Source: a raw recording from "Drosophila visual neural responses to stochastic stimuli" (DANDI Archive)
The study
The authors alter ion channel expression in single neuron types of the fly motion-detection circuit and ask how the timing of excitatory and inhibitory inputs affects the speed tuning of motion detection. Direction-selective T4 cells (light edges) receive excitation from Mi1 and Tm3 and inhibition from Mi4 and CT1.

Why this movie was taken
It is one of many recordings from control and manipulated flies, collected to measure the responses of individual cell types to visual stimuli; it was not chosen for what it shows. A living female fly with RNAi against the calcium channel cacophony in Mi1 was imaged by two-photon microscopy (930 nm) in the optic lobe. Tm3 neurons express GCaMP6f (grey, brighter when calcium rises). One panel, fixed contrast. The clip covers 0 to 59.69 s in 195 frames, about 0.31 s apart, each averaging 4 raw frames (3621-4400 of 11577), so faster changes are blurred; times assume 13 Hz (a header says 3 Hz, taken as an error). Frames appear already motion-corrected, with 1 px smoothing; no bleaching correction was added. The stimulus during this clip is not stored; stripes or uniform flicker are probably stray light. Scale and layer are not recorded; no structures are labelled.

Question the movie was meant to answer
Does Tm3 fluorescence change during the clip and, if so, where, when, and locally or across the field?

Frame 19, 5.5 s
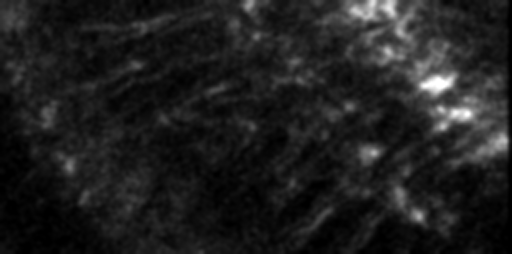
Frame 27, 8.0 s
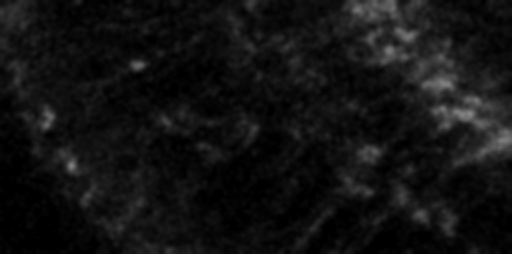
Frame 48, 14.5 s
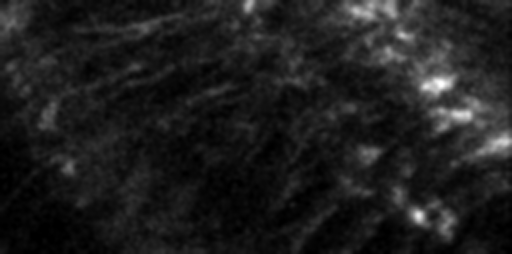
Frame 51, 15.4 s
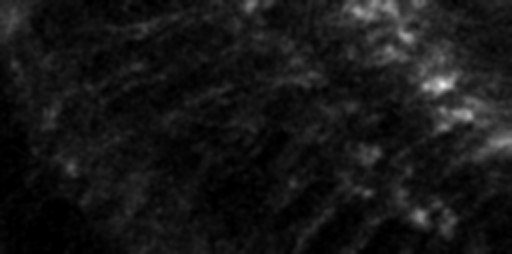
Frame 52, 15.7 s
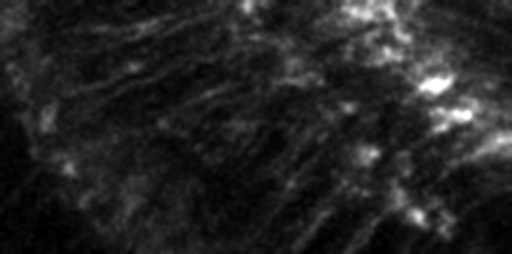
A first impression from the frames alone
A brief field-wide dip and rebound recurs just before the band peak, about 33 frames apart, so the 15.1 s dip looks like part of the cycle. Seen in frames and notes: every region dips at about 4.9, 15.1, 35.4 and 45.5 s (near frames 17, 50, 116, 149; spacings about 33, 66, 33 frames) and rebounds to the bright maximum within about a second. At least three dips follow an earlier maximum (14.5, 34.8, 44.6 s). The notes treat these dips singly, and the 15.1 s one as possibly an excitation or focus accident. Random laser or focus changes should not keep this phase. Inference: fine structure inside the cycle repeats, as expected if a stimulus segment with a fixed light-dark sequence is replayed, or if an on/off transition briefly lowers drive to all Tm3 before a rebound. A stereotyped movement locked to the same event could do the same. The dip is not established in every cycle: 25.5 s is already bright, and only the step from dimmer 56.0 s to brighter 56.3 s hints at it in the last one.

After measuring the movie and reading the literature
Dip before a ten-second peak is probably chance
Tm3 nerve cells in a fly's brain brighten about every ten seconds, very probably in step with the visual stimulus, and a short dip comes before all six maxima, but shuffled data give such a dip in nearly five of six cycles.

The tests that would decide this claim could not be run: there is no stimulus log, no full 13 Hz recording and no laser or focus monitor. The test that could be run on the dip came out against it. Shuffling the fluctuations before each peak still gives a dip in 4.8 of 6 cycles, against six seen (p = 0.21).

Tm3 neurons carry brightness increases to the fly's motion detectors. Here their calcium rises and falls across the field about every ten seconds. The reported dips are present before all six maxima, at frames 17, 50, 82, 116, 149 and 183, with drops of 16-40% followed by 1.3- to 2.1-fold rises. Some regions barely dip in some cycles (3-4%).

The ten-second cycle is more than autocorrelated noise in this fly and in four of five others. After overall brightness is removed, the pattern alternates between two states each half cycle: fine axons relatively bright in one, varicosity and edge in the other. A stimulus with two alternating conditions explains this best, though a movement locked to it may contribute, since the pattern also follows lateral shift (r about 0.4). The cycle does not start at a common time in the six flies, and an earlier apparent match between two of them depends on the assumed period.

The dip falls before the pattern switches, within the fluctuating half. That half has other troughs of similar depth, and the same detector finds six of six dips six frames earlier. A fixed-phase test is borderline (p = 0.067), and cycles resemble each other little before the peak (r = 0.15). With bins twice as long the dip is visible in only three of six cycles. The one other fly with a similar peak gives four of five dips, 3.8 expected (p = 0.68). In favour of a real event, brightness falls from two frames earlier in six of six cycles, all within a frame of one phase.

The first reader is therefore right that dips recur and that the one at 15.1 s is not a lone accident, but a separate, stereotyped fall in Tm3 activity is not shown. The averaging of four raw frames could itself shape a one- or two-frame dip. The source paper could not be opened. The nearest paper opened imaged Mi1 with flashes repeating every 10 s, so responses on this timescale are what such experiments seek. What is left as new is small, and the finding is scored low.

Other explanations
1. Real locked fall in drive, or a replayed light-dark segment, 0.18. For: 6 of 6 at one phase; the folded mean of rec_15982904 has a similar bump and trough (4.33, then 4.19; pre-peak fold correlation 0.68 over 13 points). Against: p = 0.21 and 0.067 here, 0.68 in that fly (mean drop there only 0.04, 3 of 5 cycles falling); low pre-peak correlation between cycles (0.15, 0.06).
2. Movement or focus change locked to the stimulus, 0.10. For: the pattern alternates with the cycle and its score correlates with lateral shift (r = -0.46, 0.40), so some movement through focus may contribute to the cycle. Against, for the dip: shift is unrelated to the fast signal (r = -0.05, -0.08); image pattern is nearly unchanged from before to during the dip (r = 0.99). Sharpness follows brightness (r = -0.70) and could not serve as a focus test.
3. Laser power or display, 0.02. For: dark pixels dip as well. Against: dark pixels are 45% clipped and contaminated, so this is weak either way; the dip is deeper in the upper-left axons than in four of ten other regions (uncorrected p < 0.05), and the rebound is unequal (clump/axon difference positive in 6 of 6 cycles, p = 0.006 uncorrected, frames chosen by eye).
4. Stray stimulus light: unlikely as cause of the cycle; in the other flies the dimmest pixels vary by SD 0.4-2.4 grey levels against 9.6-23 in bright tissue.
5. Sampling: each frame averages 4 raw frames, so fast flicker in step with sampling could appear as slow or jagged structure; not testable on this clip. It would hardly give a near-10 s cycle in 5 of 6 flies but could shape a one- or two-frame dip.

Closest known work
PMC13211874 (opened at matching passages), nearest: calcium imaging in the fly ON pathway, including Mi1, with 5 s ON and 5 s OFF full-field flashes (10 s per epoch). Same: repeated 10 s design and T4 input circuit. Differs: not Tm3 with Mi1 cacophony RNAi; the passages read describe no dip before a peak.
PMC11450186 (opened at matching passages): 5 s flashes, and 4 s gratings alternating with 4 s mean luminance. Differs: Tm1, Tm9, Dm12, T4/T5 in the passages read.
PMC8967382 (opened at matching passages): lamina L1-L3 transients at luminance steps. Differs: cells and stimulus.
PMC8371135 (not opened, search abstract only): Tm2, Tm9, CT1 in the OFF pathway.
PMC9474608: source paper, could not be opened.
Left as new: only this Tm3 waveform in this clip; the dip is not established as a separate event.

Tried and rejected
Withdrawn from my first version: the claim that two flies keep the same phase from the start of recording (depends on the assumed period, and four other flies differ); the claim that rec_15983209 shows no cycle (its spatial pattern does); the claim that the dip is uniform across structures (four regions differ from the axons).
High-passed fold, p = 0.002: includes the rebound, so it does not test the dip. Shared stimulus sequence between recordings at equal raw frame: best r 0.29-0.50 after choosing among 121 lags, inconclusive. Sharpness and darkest pixels as focus and laser monitors: not usable. Ten literature searches found no Tm3 record of this waveform. Not possible here: 13 Hz fold of all 11577 frames, stimulus alignment, laser monitor.

